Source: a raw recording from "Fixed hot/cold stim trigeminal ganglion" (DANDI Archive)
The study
The authors image larval zebrafish by two-photon microscopy while flowing water is warmed and cooled in a fixed sequence, to ask how neurons respond to hot and cold. The trigeminal ganglion holds the head's somatosensory neurons.

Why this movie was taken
It is one of several planes from this fish, each with its own run of the sequence. The larva is 5 days old, nac -/-, with Elavl3-H2B:GCaMP6s, a calcium indicator in neuronal nuclei that brightens as calcium rises. The file name says 'vglut', possibly a second label. The single panel is aimed at the trigeminal ganglion; neighbouring brain and ganglia may be in view, and nothing is labelled. It covers 0-1073 s in 198 frames, each averaging 5.4 s, so brief events are blurred. Pixels are 0.434 µm. Contrast is fixed; motion and bleaching are uncorrected, and sideways or depth shifts can mimic activity. Water temperature, roughly linear between points: 0 s 24.7 °C, 35 s 24.1, 84 s 19.9, 114-144 s about 24.5, 171 s 29.3, 201 s 28.5, 236 s 32.4, 327 s 31.0, 420 s 19.8, 502 s 18.7, 550 s 24.3, 633 s 25.4, 669-740 s about 31, 820 s 25.5, 878 s 24.2, 928 s 19.6, 975 s 18.8, 1029 s 27.8, 1057 s 25.7, 1073 s 28.6.

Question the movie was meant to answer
Does fluorescence in cells of this plane change with water temperature, and if so, which cells and when?

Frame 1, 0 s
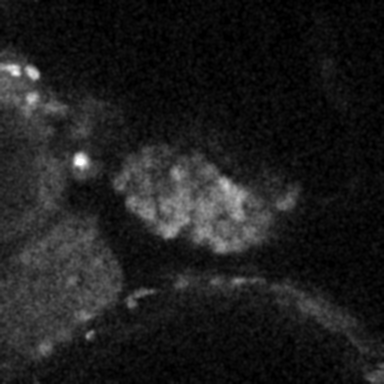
The trigeminal ganglion, probably the compact oval cluster between the brain and the rounded, dark structure that is likely the eye, holds the cell bodies of the neurons that sense touch, irritants and temperature on the head. Each neuron sends one branch into the skin, where free endings meet the water, and another into the hindbrain. In other work, TRPV1-expressing trigeminal neurons in larval zebrafish respond to heat; how cold is encoded is less settled. When channels in the skin endings open, spikes travel to the soma, calcium enters through voltage-gated channels and spreads into the nucleus, and the histone-tethered GCaMP6s brightens, with a slow rise and slower decay. Warming and cooling the water will test whether separate neurons report heat, cold or change itself.

At 24.7 °C, before the first cooling, the ganglion shows moderate, uneven fluorescence, with somewhat brighter cells along its edge facing away from the brain and a few inside. This could reflect resting calcium, spontaneous firing, sensor level or depth, so one frame cannot identify active cells. The adjacent brain is dimmer and more uniform. An intense spot between brain and ganglion might be an active or strongly expressing cell, or autofluorescent pigment; whether it follows temperature should help decide.

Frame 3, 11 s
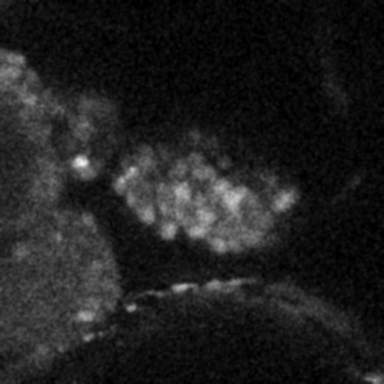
The ganglion shows no convincing response here, as expected with the water almost steady (24.7 to roughly 24.5 °C). Instead, the imaging plane is probably settling through the tissue, sampling a slightly different layer of its neurons. Over both steps, the brain's margin changes shape, bright cells at the brain's surface fade from view, and the thin segments along the eye's rim rearrange. The rim is probably not neuronal, and spiking could not reshape it or the brain together with the ganglion.

Within the ganglion, individual nuclei now stand out more clearly, and faint cells appear on the side away from the eye. Several look brighter, including some in the middle and the small group at the end far from the brain, but a nucleus coming into focus would do the same, so spontaneous firing cannot be separated out. The intense spot between brain and ganglion persists, slightly dimmer, which does not settle its identity. The 0 s pattern is therefore a poor baseline for judging the coming cooling.

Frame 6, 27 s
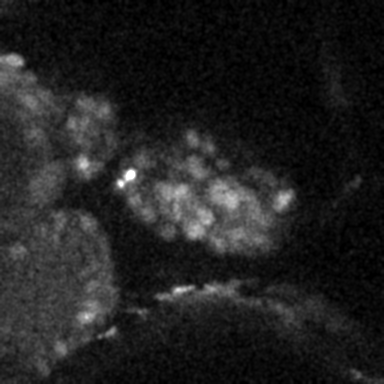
The imaging plane is still probably sinking or rising through the ganglion rather than catching a temperature response: the water has cooled only a few tenths of a degree, to about 24.2 °C. Nuclei on the ganglion's eye-facing margin fade while others sharpen on the opposite side, and the non-neuronal eye rim keeps rearranging in step.

The strongest change is in two compact spots at the brain-facing tip of the ganglion, which brighten steadily at every step and resolve from a faint streak into separate points. Neurons firing together could raise nuclear calcium this way, but the gradual sharpening during drift fits bright objects coming into focus at least as well. They look smaller than most neighbouring nuclei, so they may be condensed nuclei or autofluorescent material. A fall while their neighbours stay in focus would favour calcium.

The earlier intense spot dims as a small cluster of nuclei emerges around it, so it may belong to another cranial ganglion.

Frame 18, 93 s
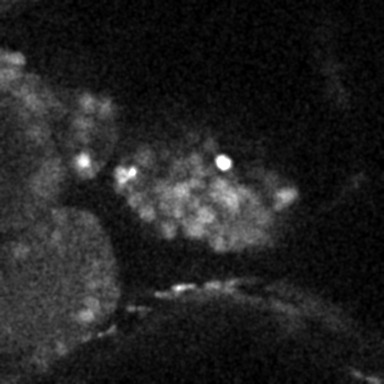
One neuron on the ganglion's margin away from the eye probably fires as the water cools, and two others may join it. Its nucleus, faint at 27 s, is clearer by 60 s (about 22 °C), then brightens steeply between 71 and 82 s as the water nears 20 °C, and is still intense at 93 s, though rewarming has begun (about 21 °C), as slow nuclear calcium and sensor decay would allow. The neuron at the end far from the brain also strengthens to a peak at 82 s and dims by 93 s. A central nucleus, level at 82 s, flashes more than fourfold brighter at 87 s, with the water near its coldest, and keeps about a third of that gain one frame later, as calcium clearance would allow. Most neighbours stay level or dim slightly, so sparse firing fits better than drift. One cooling cannot exclude chance firing; a repeat near 420 s would be the test.

In the small cluster next to the brain, the intense spot rises, falls and rises again, nearly vanishing at 60 s before returning. This favours a spontaneously active neuron over the pigment suggested earlier, with no clear link to temperature.

The paired spots at the brain-facing tip hold steady through most of the cooling, arguing against a cold response; their reshaping at 87-93 s probably reflects a new depth shift.

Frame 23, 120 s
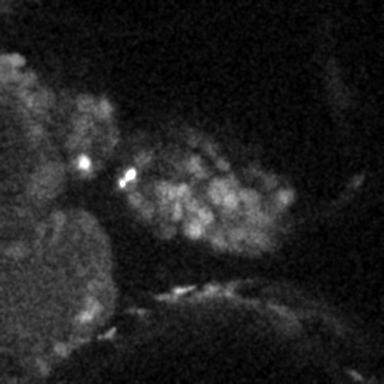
The neuron on the ganglion's margin away from the eye is probably falling silent as the cold is withdrawn. Its nucleus stays intense to 98 s (about 22 °C), then dims steeply to 109 s (nearly 24 °C) and matches its neighbours once the water levels near 24.5 °C. The steep fall starts before most nearby nuclei change, and a faint nucleus remains at the same place at 120 s, so calcium clearance explains it better than loss of focus. Because nuclear GCaMP6s decays slowly, firing probably stopped before the fall; whether it tracked cold or the cooling itself remains open.

A depth shift follows from about 109 s: nuclei on the ganglion's eye-facing edge fade and the brain changes texture. The tip spots return to a compact pair as this happens, supporting a focus effect. The intense spot by the brain dims to 103-109 s, then recovers by 114 s; since recovery coincides with the shift, my case for spontaneous firing is weaker.

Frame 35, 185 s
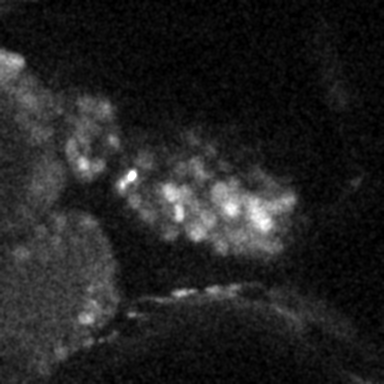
Warming has probably recruited a subset of trigeminal neurons together. The ganglion stays nearly level as the water climbs from 24.5 to about 29 °C at 174 s, then by 185 s several nuclei brighten abruptly: a group toward the end far from the brain, one near the middle that doubles, and two closer to the brain. Many neighbours change little, as expected if only some endings carry heat-gated channels such as TRPV1. The lag could reflect a firing threshold, heat reaching the skin and slow nuclear calcium. A shared touch-like input, such as a twitch of the larva, could also fire a group in one step, and nothing here reports movement.

A depth shift explains this gain poorly: the brain and the eye rim each keep their mean brightness to within about 2%, the brain keeps its texture, and ganglion nuclei gain in place. Repetition near 669 s would help separate heat from chance.

In the cluster by the brain, several nuclei emerge around the intense spot to form a ring, either from rising calcium or from a local focus change. The spot itself fades from about 153 s, before this step, which restores some support for changing calcium there.

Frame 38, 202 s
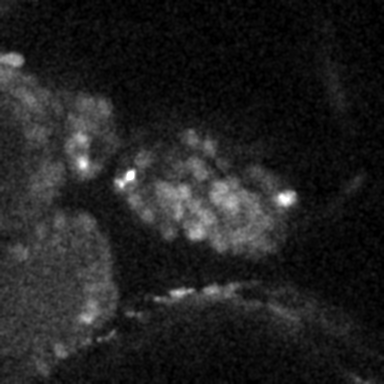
One neuron at the ganglion's end far from the brain is probably firing while the warm water cools slightly, from about 29 to 28.5 °C. Its nucleus is modest at 191 s, then brightens at 196 s and again by 202 s, while most neighbours stay nearly level. A stepwise rise confined to one cell suggests accumulating nuclear calcium. It could be a delayed heat response, a response to the slight cooling or spontaneous firing. Faint nuclei also emerge on the side away from the eye, so slow drift may add to the gain.

The neurons recruited at 185 s have dropped back together by 191 s, with the brain still unchanged. That loss is faster than the central flash at 87 s, which kept about a third of its gain one frame later. A small, brief calcium load shared by the group could clear this quickly, so it was probably one short common burst rather than sustained heat-driven firing.

In the cluster by the brain, a nucleus beside the intense spot brightens from 185 s and stays clearly above its earlier level to 202 s. It could be a first response to warm water, although focus may contribute.

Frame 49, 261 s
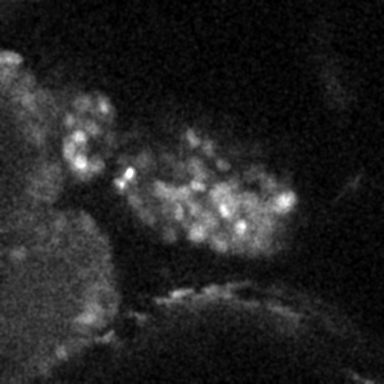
Heat is probably driving nuclei in the cluster beside the brain and, more sparsely, a few trigeminal neurons. As the water warms from 28.5 to about 32 °C, several cluster nuclei brighten from about 217 s and hold to 261 s, at roughly three times their level at 24.5 °C. The intense spot beside them does not rise in step and the brain's surface changes little, so calcium fits better than focus alone, though the ring may also have come into focus. Which ganglion these cells belong to is not shown.

Within the ganglion most neighbours stay nearly level. One nucleus in the middle flickers up at 223-228 s, climbs from 240 s and is bright from 245 to 261 s, just after the 32.4 °C peak. By 261 s a second, nearer the eye, turns intense and a third, central, begins to rise. Such sparse, staggered onsets suit endings with high thresholds, perhaps TRPV1-bearing, plus the lag of nuclear calcium.

The neuron at the end far from the brain dims by 212 s, partly recovers by 223 s, fades again through 229-240 s, then flares at 251 s. Its 202 s rise therefore looks more like intermittent firing than a response to slight cooling; the flare may still be heat-driven.

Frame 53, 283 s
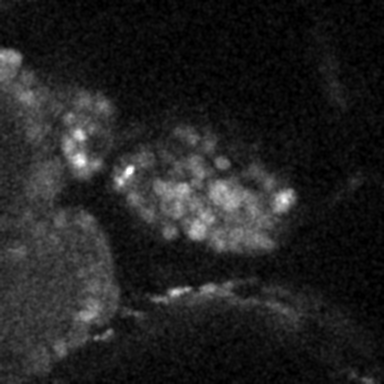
Sustained heat does not hold the ganglion's neurons active; single cells burst and fall quiet while the water stays near 31.4 °C. The two nuclei that were intense at 261 s fade over two frames and match their neighbours by 272 s, about as fast as the isolated flash at 87 s, so calcium clearance after short bursts explains them without a shift of the plane.

One compact nucleus in the middle of the ganglion, on the side away from the eye, is modest at 261 s, becomes the brightest there at 267-272 s, then fades through 278-283 s. It lies where the central nucleus flashed in the coldest water at 87 s, so it is probably the same neuron. Firing in both cold and heat suggests intermittent bursting rather than temperature coding. The neuron at the end far from the brain also peaks at 267-272 s, then dims.

The cluster beside the brain behaves differently: the nuclei that brightened from about 217 s remain bright to 283 s, as sustained firing in heat would allow. The paired tip spots persist, with no clear link to heat.

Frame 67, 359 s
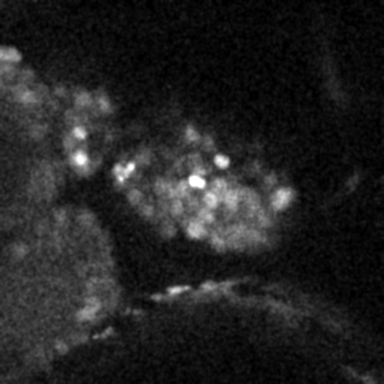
One trigeminal neuron is probably responding to the drop in temperature while the water is still warm. The round nucleus on the margin away from the eye stays faint through 332 s (about 30.5 °C), rises by 349 s (about 29 °C) and is intense by 359 s (27.7 °C). Once drift is allowed for, it lies within about 1 µm of the neuron that brightened in the first cooling, so it is probably the same cell. Firing well above the earlier 24-25 °C baseline suggests endings that sense falling temperature, or lost warmth, rather than absolute cold. The central nucleus that burst at 87 and 267 s is intense again from 354 s; since it also fired in steady heat, cooling may not be its cause. A second central nucleus begins to brighten at 359 s.

By 359 s the tip spots have reshaped and some nuclei in the cluster by the brain have faded, so the plane has probably shifted again, as at 93 s. The round nucleus began rising before this.

Earlier, in steady heat, the nucleus toward the eye that was intense at 261 s bursts again at 294-300 s and 332-343 s, and the middle nucleus from 245 s returns at 298-320 s. Their repeated rises and gradual falls suggest intermittent firing.

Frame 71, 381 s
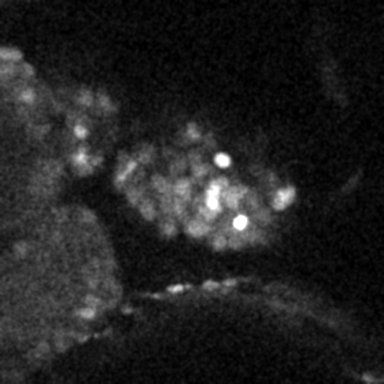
Several trigeminal neurons are probably being recruited, in sequence, by the falling temperature. The round nucleus on the margin away from the eye is intense from 365 to 381 s, at the limit of the display, so any further rise is hidden. The water is then near 25 °C, about the temperature at which this neuron was quiet at 120 s. This strengthens the case that it encodes cooling or lost warmth rather than absolute cold, although lingering nuclear calcium could contribute.

A second central neuron, already brightening at 359 s, climbs through 365 s (about 27 °C) to 381 s, and an adjoining nucleus joins by 381 s. Toward the eye, the nucleus that burst at 294 and 332 s turns intense in the last step alone; with bursts in steady heat behind it, this is probably another of them rather than recruitment by cooling.

The central nucleus that was intense at 354-359 s stays bright to 365 s, then fades over 370-376 s while cooling continues, so it was no sustained cooling response. The fall takes two to three frames, as after its earlier bursts. The tip spots merge into a fading streak over the same period, so drift may explain part of that loss.

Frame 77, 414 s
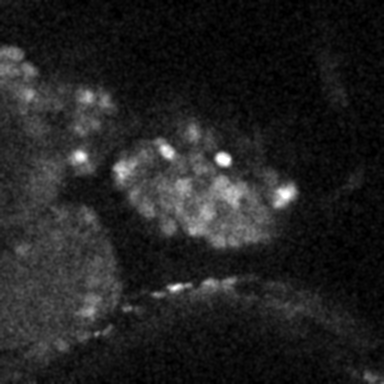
Trigeminal neurons seem to split into sustained, brief and late responders as cooling continues from 24 to about 20.5 °C. The round nucleus on the margin away from the eye stays intense throughout, suggesting continued firing. The neuron at the end far from the brain also strengthens, to 414 s. One of the two adjoining central nuclei dims sharply by 392 s, but the other fades gradually and blends with its neighbours only around 408 s. The intermittently firing nucleus toward the eye falls over 392-403 s. These falls are graded and unequal, so declining calcium, through adaptation or a limited temperature range, fits better than focus alone.

A neuron on the same margin, closer to the brain, appears at 409 s (about 21 °C) and is bright by 414 s, probably from a colder threshold. It stayed dark in the first cooling, when the water briefly neared 20 °C, so it is not the first-cooling neuron.

In the cluster beside the brain, the nuclei that were bright in the heat fade steadily as the water drops below about 25 °C, as cells driven by warmth should. The intense spot dims at 381-387 s and returns by 392-398 s; it was just as bright in warm water, so this is no sign of cold drive.

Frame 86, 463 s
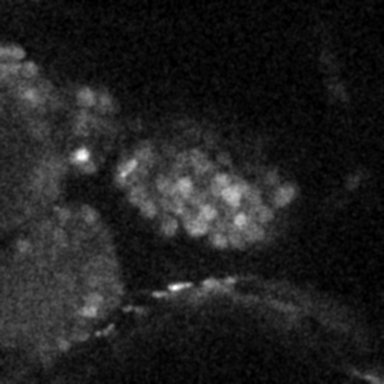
The two neurons on the margin away from the eye probably stop firing although the water stays cold, so they seem to signal cooling rather than cold itself. Temperature levels off, from about 20.5 °C at 414 s to 19.7 °C at 425 s and 19 °C at 463 s. The neuron closer to the brain drops to a faint remnant by 425 s. The round nucleus fades more gradually, still sharply outlined through 436 s and nearly gone by 463 s, as expected from slow nuclear calcium clearance after adaptation. The neuron at the end far from the brain also dims after 436 s. My colder-threshold reading at 414 s therefore needs qualifying: that response does not persist in colder water. A depth shift around 458-463 s, when the tip spots become a streak, may exaggerate the final loss.

Near the eye-facing side, the intermittently firing nucleus that was intense at 381 s brightens again by 436 s, stays intense to about 458 s and is fading at 463 s while its neighbours stay level. Having fired in heat and cold alike, it is probably bursting spontaneously, although this is its longest burst so far. The intense spot in the cluster beside the brain persists, much as it did in warm water, so it gives no evidence of cold-driven firing.

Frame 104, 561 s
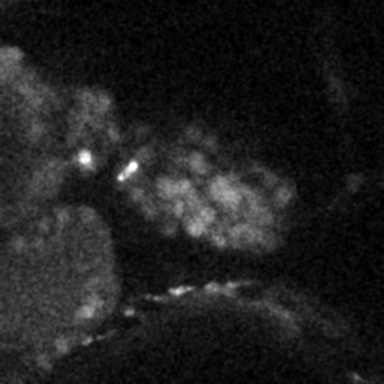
The coldest water sees single neurons firing intermittently, while rewarming recruits no clear group. The round nucleus on the margin away from the eye, faint at 463 s, returns to moderate brightness at 479 s, still distinct at 496 s (about 19 °C). It lies in the same place as before, so the neuron I thought silenced at 463 s had paused or slipped from focus, and coding of cooling alone is less secure. It fades by 507 s, before the water has warmed appreciably.

The central nucleus that burst at 354 s is intense again at 501-507 s, with the water at its coldest, 18.7 °C, and is already falling by 512 s. Rewarming therefore did not trigger it, and bursts in heat, cooling and steady cold now mark it as an intermittent neuron. A nucleus on the margin closer to the brain flashes at 517 s, and another beyond the far margin at 528 s (about 21.5 °C); these could be brief warming responses, chance bursts or cells passing through focus. By 561 s, near 24.5 °C, the ganglion is fairly even, and the far-end neuron stays dim throughout the rewarming.

The intense spot beside the brain flares at 528-539 s, without a clear thermal link. An extra bright object joins the tip spots at 479 s and is gone by 496 s, so drift probably contributes.

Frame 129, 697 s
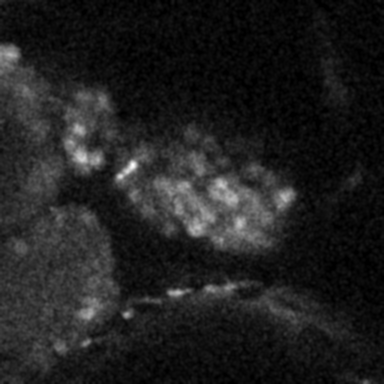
Sustained heat probably recruits the cluster beside the brain again and a few trigeminal neurons, rather than the ganglion as a whole. The ganglion stays largely level from 561 to 632 s (24.5-25.4 °C), except that the intermittently firing nucleus toward the eye bursts at 610 s, at a steady 25 °C. That burst without a thermal trigger confirms it as spontaneously active. The warming itself, to about 31 °C by 675 s, evokes little. The neuron at the end far from the brain brightens from about 683 s and is clear by 697 s, with the water still hot. It also flared in the first warm period, so I was too quick to treat it as merely intermittent: delayed heat sensitivity is now plausible, although it was bright in cooling water too. The nucleus toward the eye bursts again, peaking at 692 s. The broad recruitment of 185 s recurs at most weakly, around 681 s.

In the cluster, one nucleus strengthens from about 670 s, as the water nears 31 °C, and several form a bright arc by 697 s, as in the earlier heat, having been dim throughout the cold and at 25 °C. A repeat at similar temperature makes a heat response probable. Warming might still shift local focus, but the steadier tip spots and eye rim argue against a large shift across the field.

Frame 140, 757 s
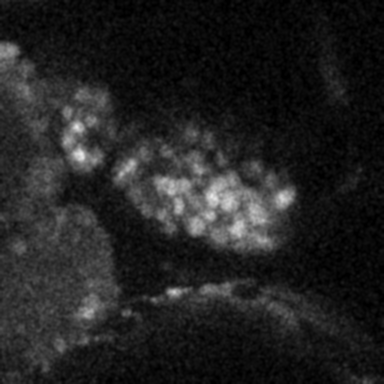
Sustained heat probably keeps one neuron active, while others brighten only briefly. The neuron at the ganglion's far end stays bright throughout, strongest at 719 and 741 s, with the water near 31 °C. This supports delayed heat sensitivity, and its brightness at 757 s (about 30.5 °C) could be continued firing or slow calcium clearance. The intermittently firing nucleus toward the eye returns at 730 s, dims, then flares at 746 s beside a second. The arc of nuclei in the cluster beside the brain stays bright, as sustained heat drive would predict.

The recurrently bursting central nucleus turns intense at 735 s, before cooling starts, and peaks at 741-746 s, so cooling did not trigger it. By 757 s these flares are subsiding while a group of ganglion nuclei brightens together for one frame. The group partly overlaps the one recruited at 185 s, also in warm water, and neither the brain nor the eye rim changes brightness, so brief shared firing explains the gain better than a depth shift. What excites the group is not shown; movement of the larva is one possibility. At 719 s, one far-margin nucleus and an object beside the tip spots flash together and dim by 730 s; drift could equally explain that.

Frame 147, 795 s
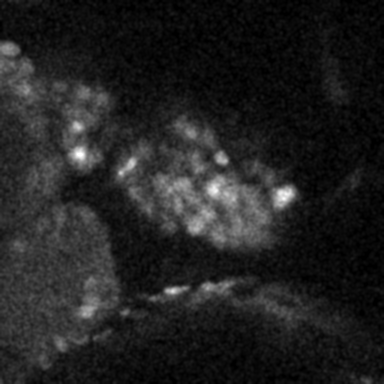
One neuron on the ganglion's margin away from the eye probably responds to falling temperature again. Its round nucleus is barely visible at 757 s, emerges at 763 s (about 30 °C), climbs to clear brightness by 773 s (29.6 °C) and stays bright to 795 s (27.7 °C), dimming at the end. It lies where the round neuron of the first two coolings did, so a repeat in still-warm water supports sensing of cooling or lost warmth rather than absolute cold.

At 784 s a group of ganglion nuclei flashes together for one frame: the set toward the far end, one near the middle and two closer to the brain, closely matching the group at 185 s. The brain and the eye rim keep their brightness and the gain falls on the same nuclei, so these neurons probably share an input and fire together. Both clear events came in warm water near 29 °C, once soon after warming and once during cooling, so temperature change of one direction cannot be the trigger; warmth itself or touch-like input from movement remain possible.

The far-end neuron brightens further as the water cools, so my reading of it as a sustained heat responder is less secure; slow calcium clearance alone would not raise its signal. A nucleus farther out peaks only at 773 s. The cluster beside the brain loses some of its arc, while one of its heat-bright nuclei and the intense spot persist.

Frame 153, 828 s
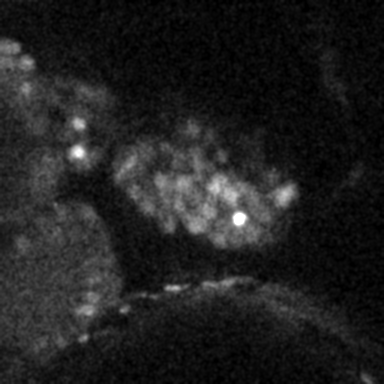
The round neuron on the margin away from the eye probably stops firing while the water is still cooling, from about 27 to 25.5 °C. Its nucleus dims by 801 s and is faint by 806 s, before any field-wide shift. In the second cooling the same cell stayed bright to about 20.5 °C, so this response is briefer. Its endings may adapt, or the slower cooling (about 0.09 versus 0.13 °C/s) may drive them less.

Other neurons flare separately. The recurrently bursting central nucleus brightens at 806 s, peaks at 812 s and fades by 822 s. The intermittently firing nucleus toward the eye, in the half far from the brain, flashes at 801 s, decays over the next two frames and is intense again at 828 s. Its graded decay, as after its earlier bursts, fits calcium clearance; having fired in heat, cold and at a steady 25 °C, it shows no clear thermal link.

The far-end neuron dims by 822-828 s, as a delayed heat response might, but the tip spots and brain-side cluster also fade then, so depth probably contributes.

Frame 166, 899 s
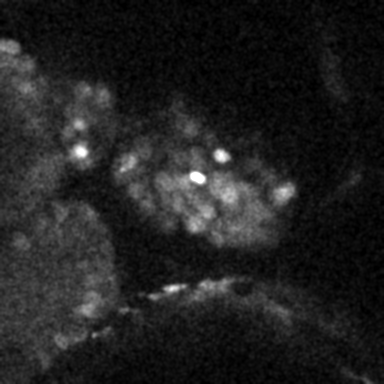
One trigeminal neuron probably responds to the renewed cooling, and a second fires with it. Ganglion neurons stay largely level to 888 s (about 23.3 °C), then by 899 s (about 22.3 °C) the round nucleus on the margin away from the eye and a central one both turn intense while most neighbours do not. The round nucleus lies in the same place as in the earlier coolings, so it now joins in all four, yet starts near 22-23 °C after a 24 °C baseline and near 29-30 °C from warm water. Such shifting onsets suit a neuron tuned to falling temperature, rather than to a fixed cold threshold or lost warmth alone. The central one is the recurrent burster, which has also fired in steady heat and steady cold, so its part here may be chance. A nucleus in the brain-side cluster also sharpens, so focus may add to the gain.

During the slower cooling before this, the round nucleus flares at 839 s and a central one at 845-850 s, each briefly, perhaps spontaneously. The far-half nucleus, intense at 828 s, fades through 839 s and is lost by 850 s while its neighbours persist, as a burst followed by calcium clearance would.

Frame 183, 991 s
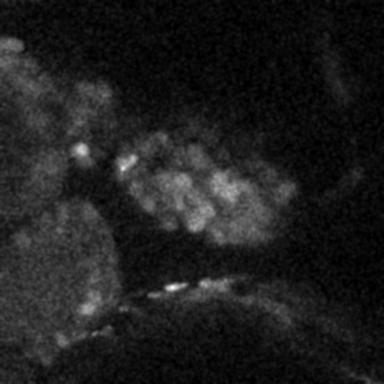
Cooling and cold make a few trigeminal neurons fire in short, separate bursts rather than continuously. The central neuron intense at 899 s is down to a remnant by 915 s (about 20.8 °C) and soon gone. The round nucleus on the margin away from the eye also dims by 910-915 s, while the water is still cooling fast. The intermittently firing nucleus in the eye-facing part of the far half bursts at 915-920 s, then fades through 931 s, as calcium clearance would allow.

The round nucleus rises again from 937 s and peaks at 948 s, near 19.3 °C and with little cooling left, while its neighbours stay level. Tuning to falling temperature alone, as I argued at 899 s, now looks too simple; intermittent firing in the cold probably adds to it. It stays faint but distinct to 975 s and vanishes by 991 s, in rewarming water (about 21 °C). The brain-side cluster fades in that step too, so a depth shift may contribute.

The far-end neuron stays above its 25 °C level through the coldest water, though dimmer than in the heat, and loses this signal as the water rewarms, weakening my case for its heat sensitivity.

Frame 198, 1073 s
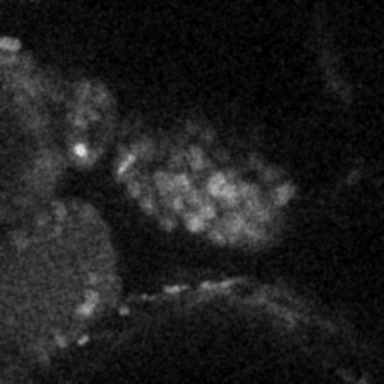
Rapid rewarming does not visibly recruit the ganglion: its neurons stay largely level from 991 s (about 21.5 °C) through 1030 s (27.8 °C), so warming from cold is a weak stimulus for the cells in this plane. The brain-side cluster nuclei that were bright in both hot periods also stay dim, apart from slight flickers. The water now stops short of the 29 °C or so at which they began to brighten before, so this absence fits a threshold above about 28 °C.

The brief dip that follows, from 27.8 to 25.7 °C, evokes at most weak signals. The round nucleus on the margin away from the eye becomes faintly visible at 1046-1057 s, far below its brightness in the full coolings, and is gone by 1073 s; a small, short cooling may barely drive it, or focus may explain it. The far-end neuron rises modestly by 1046 s and holds to 1073 s, again well short of its earlier peaks. The only intense event is another burst of the intermittently firing nucleus toward the eye, at 1062-1068 s.

The eye rim thins at about 1040 s, so the depth shifts again. The intense spot beside the brain flickers without any thermal link.

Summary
Trigeminal neurons put free endings in the head skin; when channels there open, spikes reach the soma, calcium enters the nucleus and GCaMP6s brightens, then fades slowly. Here most ganglion neurons stayed near their resting level through cooling and warming, while a few brightened singly.

Cooling gave the clearest ganglion signal. One round nucleus on the margin away from the eye, in the same place each time to within about 1 µm, brightened at 60-103 s, from 349 s until it faded by 463 s in steady cold, at 773-795 s and at 893-904 s, with extra activity at 479-496 s and 937-953 s.

Heat gave its clearest signal outside the ganglion: nuclei in the cluster beside the brain rose about threefold in both hot periods and fell in the cold. Within the ganglion, a group of nuclei flashed together at 185 s and again at 784 s, with weaker partial repeats. Two other neurons, one central and one toward the eye, burst in hot, cold and cooling water alike. Depth shifts recurred.

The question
Partly. Fluorescence in a few cells probably changes with temperature. The margin neuron brightens in all four coolings; its onset near 29-30 °C from warm water and 22-23 °C from a 24 °C baseline suggests sensitivity to falling temperature, with some firing in steady cold. Nuclei in the brain-side cluster follow heat: bright from about 29 °C at 185-202 s through 385 s, and again from about 670 s into the 820s, but dim in the final rewarming, which stopped short of 29 °C. A nucleus in the matching part of the neighbouring plane of this fish, in a separate run, also rose in both hot periods, which one local shift of focus would not easily explain, though both also brightened briefly in cooler water. The far-end neuron brightens in heat and in cooling and is dimmest in rewarming. The bursting neurons do not follow temperature: the central one fires at 87, 267, 354, 501, 735, 806 and 899 s. Drift and spontaneous bursts limit the answer; dim cells cannot be called unresponsive.

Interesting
1. The margin neuron's onset shifts from about 29-30 °C, cooling from warm water, to 22-23 °C from a 24 °C baseline. Its endings may adapt to recent temperature, so that cooling matters more than a fixed threshold. Moderately sure. Vary cooling rate and starting temperature independently, imaging volumes with a calcium-independent nuclear label.

2. Largely the same group of ganglion nuclei flashed for a single frame at 185 and 784 s, while brain and eye rim stayed unchanged. They may share an input, perhaps skin movement during a twitch, or be primed by warmth, since both events came near 29 °C. Moderately sure they fired together, unsure why. Film the tail and jaw during imaging, add gentle touch at several temperatures, and test *trpv1* mutants.

3. The brain-side cluster holds nuclei that stay bright through heat beside an intense spot with no consistent thermal link. The heat-following cells could belong to another cranial ganglion or be outlying trigeminal neurons. Moderate confidence in the heat link, low in the identity. Trace their projections, step temperature between 27 and 32 °C to find the threshold, and correct depth with a second, calcium-independent label.

